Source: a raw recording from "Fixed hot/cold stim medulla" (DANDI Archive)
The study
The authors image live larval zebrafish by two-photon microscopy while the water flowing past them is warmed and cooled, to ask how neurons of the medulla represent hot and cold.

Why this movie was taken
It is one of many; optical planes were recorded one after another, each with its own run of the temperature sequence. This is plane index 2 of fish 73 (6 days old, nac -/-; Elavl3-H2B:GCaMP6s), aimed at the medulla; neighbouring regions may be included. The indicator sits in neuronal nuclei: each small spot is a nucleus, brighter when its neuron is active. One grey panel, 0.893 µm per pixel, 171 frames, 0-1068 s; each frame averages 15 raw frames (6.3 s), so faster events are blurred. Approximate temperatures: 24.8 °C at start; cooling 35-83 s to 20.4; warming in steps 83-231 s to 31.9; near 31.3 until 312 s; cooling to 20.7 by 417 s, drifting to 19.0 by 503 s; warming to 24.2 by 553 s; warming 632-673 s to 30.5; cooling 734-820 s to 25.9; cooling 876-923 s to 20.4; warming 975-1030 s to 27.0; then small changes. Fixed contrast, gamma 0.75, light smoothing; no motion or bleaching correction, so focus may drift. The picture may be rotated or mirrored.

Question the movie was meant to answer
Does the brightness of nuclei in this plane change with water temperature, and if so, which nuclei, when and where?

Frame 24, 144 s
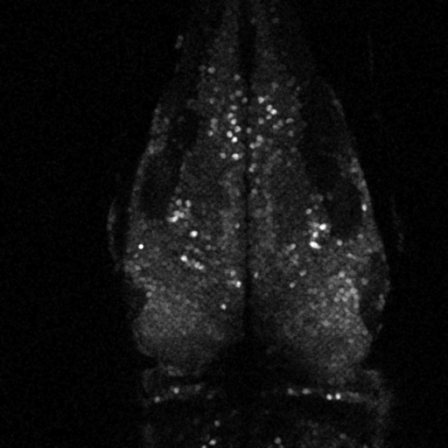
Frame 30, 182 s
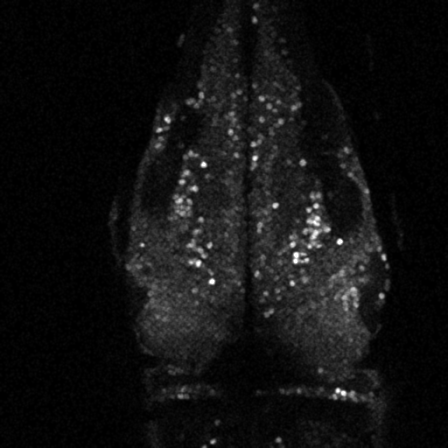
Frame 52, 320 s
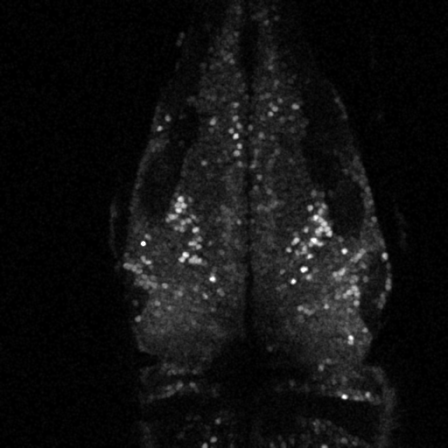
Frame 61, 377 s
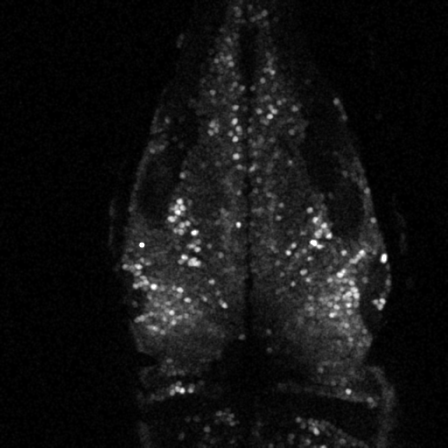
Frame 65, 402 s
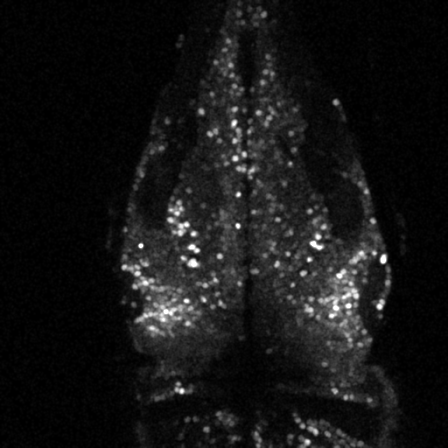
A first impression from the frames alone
A mirror-image pair of neurons marks each departure from deep cold. The same two marginal positions light up around 88-113 s, 484-534 s and 980-1005 s, both visible at 515-521 s and 986 s, when the rostrolateral groups fade. They fade before warming ends and do not mark warming from 25 °C. Paired, identifiable cells signalling the end of cold are not predicted by the background. The second rise began before recorded warming, so these cells could be delayed cold cells or neurons that respond as cold drive is withdrawn. A marginal brightening at 553 s may be part of that burst.

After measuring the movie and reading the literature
Two mirror-image neurons brighten around cold's end
In one recording of one young zebrafish, a neuron at each side edge of the hindbrain lit up around the end of all three cold spells, but in the longest spell it began about 20 seconds before warming is listed, and no other recording opened showed a pair doing this all three times.

Two tests that matter most could not be run: the raw temperature trace before the second warming, and behaviour. The only other candidate pair also came out partly against the first reader's idea.

What is seen: when the water cooled, large rostrolateral groups of nuclei lit up and then faded. Two isolated nuclei on the outer margins of the medulla, at mirror positions to about 2 px, did something different. In this one movie, 2 of 2 brightened around 3 of 3 cold exits, roughly three- to fivefold, with a correlation of 0.85 and a flat local background. Picked from exits 1 and 3 they were the top two of 705 spots and also the top two at exit 2, although I had first located them from exit 2. Averaging to 6.3 s, single-plane imaging and display scaling cannot create the pattern; clipping may limit peak heights.

The observation is confirmed; its reading needs narrowing. At exits 1 and 3 the rise starts at the listed turn. At exit 2, after the longest cold, the right cell starts at 483 s and the left more gradually, about 20 s before listed warming at 503 s. The right cell also fired at 62 s during cooling and at 144 s, so the pair is not a pure exit marker.

Other movies: 0 of 5 repeat the full pattern. In plane 5 of the same fish a left-side nucleus at or near the matched position rises early at two exits, 464-477 s and 967 s, but has no right partner and is brighter at 125 s than at its first exit. In fish 89 a marginal mirror pair starts at about 465-480 s, before listed warming at 495 s, yet mostly fades during that warming, is weak in the other two cold spells, and its right cell is also bright at the movie's start. Fish 95 has no such pair.

The leading explanation is withdrawal of cold drive, by warming or adaptation, at about 40%. The right cold group fell from 48 to 36 before the early rise, but then recovered to 40, and a similar fall in the third spell produced nothing until the turn. A delayed or accumulated-cold response (25%) fits fish 89 better; a gated warming detector (20%) fits exits 1 and 3. Cause, circuit and identity are untested.

Other cells share broader cold-exit timing, 8 of 693 here and 14 of 790 in fish 89, so the pair may be the sharpest members of a class.

The nearest paper opened, PMC10624821, describes ON/OFF thermal neurons in flies. What remains new is the paired hindbrain position and the early rise. The source paper was not found.

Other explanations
1. Delayed or accumulated-cold cell: about 25%. For: onset about 63 s (event 2) and 57 s (event 3) after reaching about 20.5 C; the fish 89 pair starts about 60-70 s after reaching 18 C, is strongest in the longest cold, and fades in warming. Against: event 1 onset comes only about 5 s after 20.4 C, at the turn; event 3 onset coincides with the turn.

2. Warming detector gated by low temperature, with an unlisted small upturn before 503 s: about 20%. For: timing in events 1 and 3; listed temperatures are approximate. Against: listed leads of about 10-40 s in separately recorded runs; no special whole-population step at 475-500 s.

3. Motor or arousal-state cells: about 10%. For: in fish 89 and 95 many marginal cells fire in the blurred burst near 986-1000 s; 0.7-0.9 px motion after the event 3 onset. Against: little motion at onsets and signals lasting tens of seconds. Behaviour was not supplied.

4. Focus drift, bleed or neighbour movement: under 5%. Flat ring background and visible dim nuclei argue against.

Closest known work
Nearest: PMC10624821 (opened in passages). Its introduction describes Drosophila thermosensory projection neurons ranging from absolute 'thermometers' to fast-adapting ON/OFF responders at the onset or offset of a thermal transient. Same: an onset/offset thermal class. Different: insect, main result on rate-driven ON bursts. Left as new, if it holds: a mirror pair at the lateral hindbrain margin of a vertebrate active around cold exit, with a rise that can precede listed warming.

PMC4843090 (opened in passages): cockroach warm projection neurons, thought to be inhibited via interneurons driven by cold receptors. Same: possible mechanism. Different: insect, not tied to exit from deep cold.

PMC9946826 (opened in passages): mouse cortical cool and warm cells, transient and sustained. Same: vertebrate temperature imaging. Different: cortex; no cold-exit cell in the passages read.

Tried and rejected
Focus or motion artefact: rejected. Pure tonic cold cells: rejected, since the large signal is absent through most of each cold spell, though L has a small tonic cold component. General warming cells: rejected, apart from R at 144 s.

Uniqueness: weakened. A strict three-exit test found 8 of 693 spots here and 14 of 790 in fish 89, against 0-2 with shifted windows; fish 95 and plane 5 had 1 each, at other places. A looser two-exit test failed as evidence in the main movie: 13 found, up to 13 with shifted windows, and plane 5 had 3 against up to 9. These tests reused inspected windows.

Candidate counterparts rejected: fish 89 (90,189) and (322,158) (brief bursts); fish 95 (116,119) and (326,150) (fire between exits); plane 5 (371,235) (noisy).

Fish 89 right cell (325,167): kept as a candidate, but it is also about as bright near the start of the movie, near 24 C.

Plane 5 left match: about 2 px using local left-side registration, but about 8 px using whole-field registration. Plane spacing is unknown, so it may be the same nucleus or a neighbour.

